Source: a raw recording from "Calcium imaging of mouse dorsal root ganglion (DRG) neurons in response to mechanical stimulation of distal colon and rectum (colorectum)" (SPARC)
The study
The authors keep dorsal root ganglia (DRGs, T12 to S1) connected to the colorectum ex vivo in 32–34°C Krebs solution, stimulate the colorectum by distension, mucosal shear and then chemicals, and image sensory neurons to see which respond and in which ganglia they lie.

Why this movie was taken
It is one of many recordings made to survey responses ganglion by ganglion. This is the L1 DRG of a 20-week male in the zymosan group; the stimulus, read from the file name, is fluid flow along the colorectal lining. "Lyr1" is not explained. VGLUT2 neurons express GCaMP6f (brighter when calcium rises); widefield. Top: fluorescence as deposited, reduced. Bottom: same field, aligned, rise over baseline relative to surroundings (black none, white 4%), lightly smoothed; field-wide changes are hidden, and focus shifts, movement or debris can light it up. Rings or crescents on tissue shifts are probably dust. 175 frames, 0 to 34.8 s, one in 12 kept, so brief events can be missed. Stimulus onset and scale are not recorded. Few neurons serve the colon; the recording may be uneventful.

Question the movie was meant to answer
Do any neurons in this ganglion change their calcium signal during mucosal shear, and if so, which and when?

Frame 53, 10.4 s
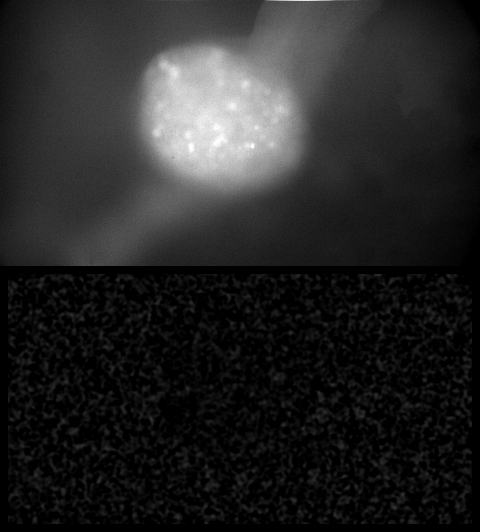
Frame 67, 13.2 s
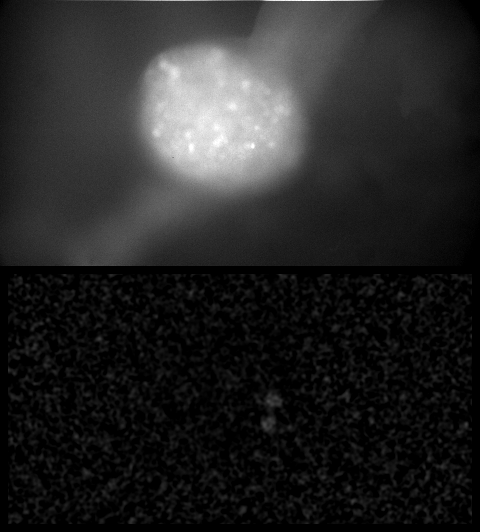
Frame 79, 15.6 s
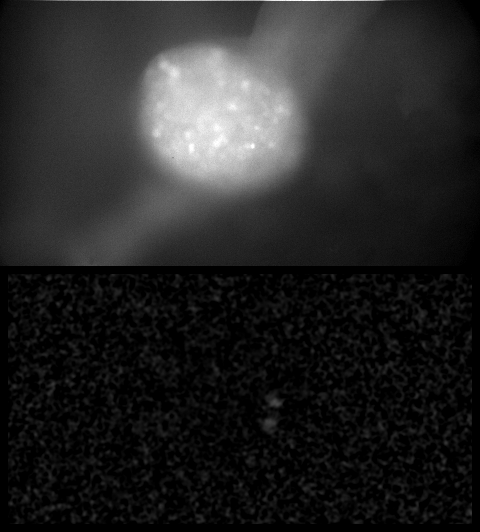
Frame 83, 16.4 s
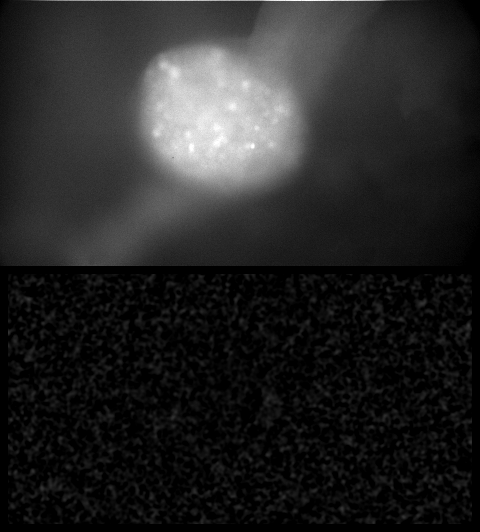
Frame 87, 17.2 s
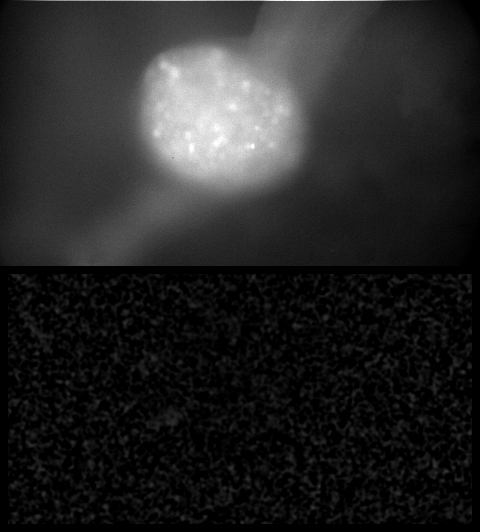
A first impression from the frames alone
Two neighbouring neurons rise, plateau and decay together. Seen: two filled, fixed spots appear by 13.2 s, hold to about 14.8 s near 1.5% and 1.1 to 1.2%, then dim together and are nearly gone by 16.4 s, while the ganglion holds still and no other cell joins. Per the notes, two spots at matching places also rise together in other recordings of this ganglion, some at a different focus. Established: coupled activation of neighbouring DRG neurons has been reported in mice (cited in PMC9916822). Inference: a shared receptive field, a common influence or coupling could explain it; two parts of one large cell or out-of-focus light from a third source are not fully excluded. Repeated co-activation in a nearly silent ganglion is the least expected event here.

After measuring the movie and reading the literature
Two ganglion spots shared six activity episodes
In one ganglion of one mouse, still attached to the bowel, two separate bright spots, probably two nerve cell bodies a few cell widths apart, took part together in all six episodes of activity seen for either of them across four recordings; why they do so is untested.

First, what is missing. Nothing here tests why the two spots act together: there is no full-rate lag, gap-junction blocker, single-cell stimulation, z-stack, stimulus time or saline ganglion. The data are one ganglion of one mouse.

What is seen. Sensory neurons of the gut are sparse in a ganglion, so two neighbours that act as one would suggest shared wiring at the bowel or contact within the ganglion. In the L1 ganglion two spots 23.5 px apart rise at about 13 s, peak near 14.4 s and are at half height by about 15.8 s. The event is in the deposited fluorescence after alignment (about 2.5% and 2.1%; r 0.78), and discs at the same distance from A show nothing comparable (r at most 0.09). Motion, saturation and repeated frames do not explain it. It is a rounded peak rather than a plateau.

Across all four recordings of this ganglion, under shear and distension, the spots shared 6 of 6 episodes (about 8 peaks; 4 episodes complete). If Lyr1 and Lyr2 files overlap in time, which other cells do not support, about 4 are independent. Of 115 frames with A above 0.5%, B was also up in 113; of 122 with B up, A was up in 113.

What speaks against unity. In Lyr1 distension, A was clearly up while B was weak for three frames of a decay, and r is only 0.57. B/A ranges from 0.56 to 1.08, although it stays at 0.75-0.86 in the large Lyr2 peaks. B may lead by up to about one frame. Other pairs also pass r 0.8, many probably through drift.

Two cells? In the sharp plane there are two compact spots with a dark gap, B has the larger tail in 4 of 4 recordings, and no other active cell throws a copy at this offset. Soma plus axon coil of one neuron remains possible.

Why together? Inferred only. Two afferents excited by the same peripheral event is the ordinary account (about 50%). Coupling in the ganglion (about 28%) is a serious rival: neuron-neuron dye coupling rises from 0.7% to 12.1% in mouse colitis (PMC4602093), but with another irritant and without recording activity. Larger co-firing clusters follow nerve injury (PMC12140901).

The source passages read report no pair timing. What is left as new is one fixed, repeatedly co-active pair in a bowel-connected ganglion: a new case of a known kind. The decisive steps are lag at 60 frames/s, a z-stack and carbenoxolone.

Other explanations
1) Coupling inside the ganglion (gap junctions or glia), about 28%. For: shared 6 of 6 episodes; neuron-neuron dye coupling rises to 12.1% from 0.7% in DNBS colitis (PMC4602093), and this mouse is in the zymosan group (a different irritant). Against: the spots do not touch; no blocker or lag test; variable B/A ratio; A was clearly up with B weak in frames 4-6 of Lyr1 distension; dye coupling 0/148 in young adult mice (PMC9916822).
2) One neuron seen twice (soma plus coiled or branching axon), about 12%. For: near-identical traces. Against: two compact round spots with a dark gap; B has a relatively larger tail in 4 of 4 recordings (tail/peak A vs B 0.15/0.25, 0.12/0.22, 0.22/0.39, 0.33/0.56), though parts of one cell can clear calcium differently. About 90 um apart if the field is about 1.9 mm wide; that scale is assumed.
3) Common local drive in the ganglion (vessel, transmitter), about 7%. Published evoked clusters average 10.5-21.1 cells, not two.
4) Optical ghost or third out-of-focus source, about 2%. 0 of 6 other active cells gave a comparable copy at either offset, though weak correlations (r up to 0.50) occurred at noise-level amplitude.
5) Motion, focus or processing, about 1%.

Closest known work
Nearest opened: PMC4602093 (passages), review of mouse DNBS colitis: neuron-neuron dye coupling in DRG 12.1% vs 0.7%, and more glial coupling. Same: mouse DRG, colonic inflammation, few coupled neurons. Differs: dye, isolated ganglia, no paired activity. Left as new: one fixed two-spot pair co-active over repeated recordings in a bowel-connected ganglion, cause unproven.
PMC12140901 (opened, passages): clustered firing of adjacent DRG neurons after nerve injury. Same: neighbouring DRG neurons active together by calcium imaging. Differs: nerve injury, evoked clusters of 10.5-21.1 cells, no fixed pair.
PMC9916822 (opened, passages): neuron-glia dye coupling in aged, not young, mice.
PMC6513768 (opened, passages): same method in L5-S1; topological clustering, no paired timing found by keyword.
PMC11017743, PMC5106201 (opened, keyword search): DRG GCaMP imaging, nothing on coupled pairs found.
Not openable: Kim 2016 PMC5017920 and Zheng 2022 PMC8776619. By title these may be closer than any paper opened, so novelty is limited.

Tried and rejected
Rejected: motion/focus; chance and regional signal (shift null, ring controls); optical ghost; zero-lag simultaneous Lyr1/Lyr2.
Could the processing make it? Aligned difference panel: no, it is in the deposited top panel, but temporal smoothing raises r (0.78 to 0.94 in the main movie; 0.57 to 0.84 in Lyr1 distension). Keeping 1 frame in 12: cannot create two spots, but hides lag and fast differences. A single-spike transient lasts about 1.3 s (paper), so one above noise should be sampled several times; weaker solo events could be missed. Widefield projection: two sources at different depths could look like neighbours, and true spacing may exceed the seen 23.5 px.
Measurements against my reading: frames 4-6 of Lyr1 distension have A above 5 and B below 2 noise units; B/A there 0.56, against 0.96 in that file's other episode and 1.08 on the first shoulder of Lyr2 shear. Above 0.5%, 2 frames are A-only and 9 B-only (positions not checked, B's slower tail is a likely cause). Lyr1 distension is weak: derivative r 0.26 against a null 99th percentile of 0.19. Ring-control maximum 0.36 and ganglion maximum 0.63 in Lyr2 distension. B may lead A: bootstrap excludes zero in 1 of 4 recordings (-0.26 to -0.03 s), and raw cross-correlation gives -0.22 s in Lyr1 distension, about one frame. High correlation alone is not rare: pairs with r > 0.8, this pair included, number 2/28, 5/45, 1/15 and 4/28 in the four recordings and 0/6 and 8/406 in the other mice. Some are close (20 px, r 0.82; 13 px, r 0.87); many look like slow drift or motion, which I did not separate formally.

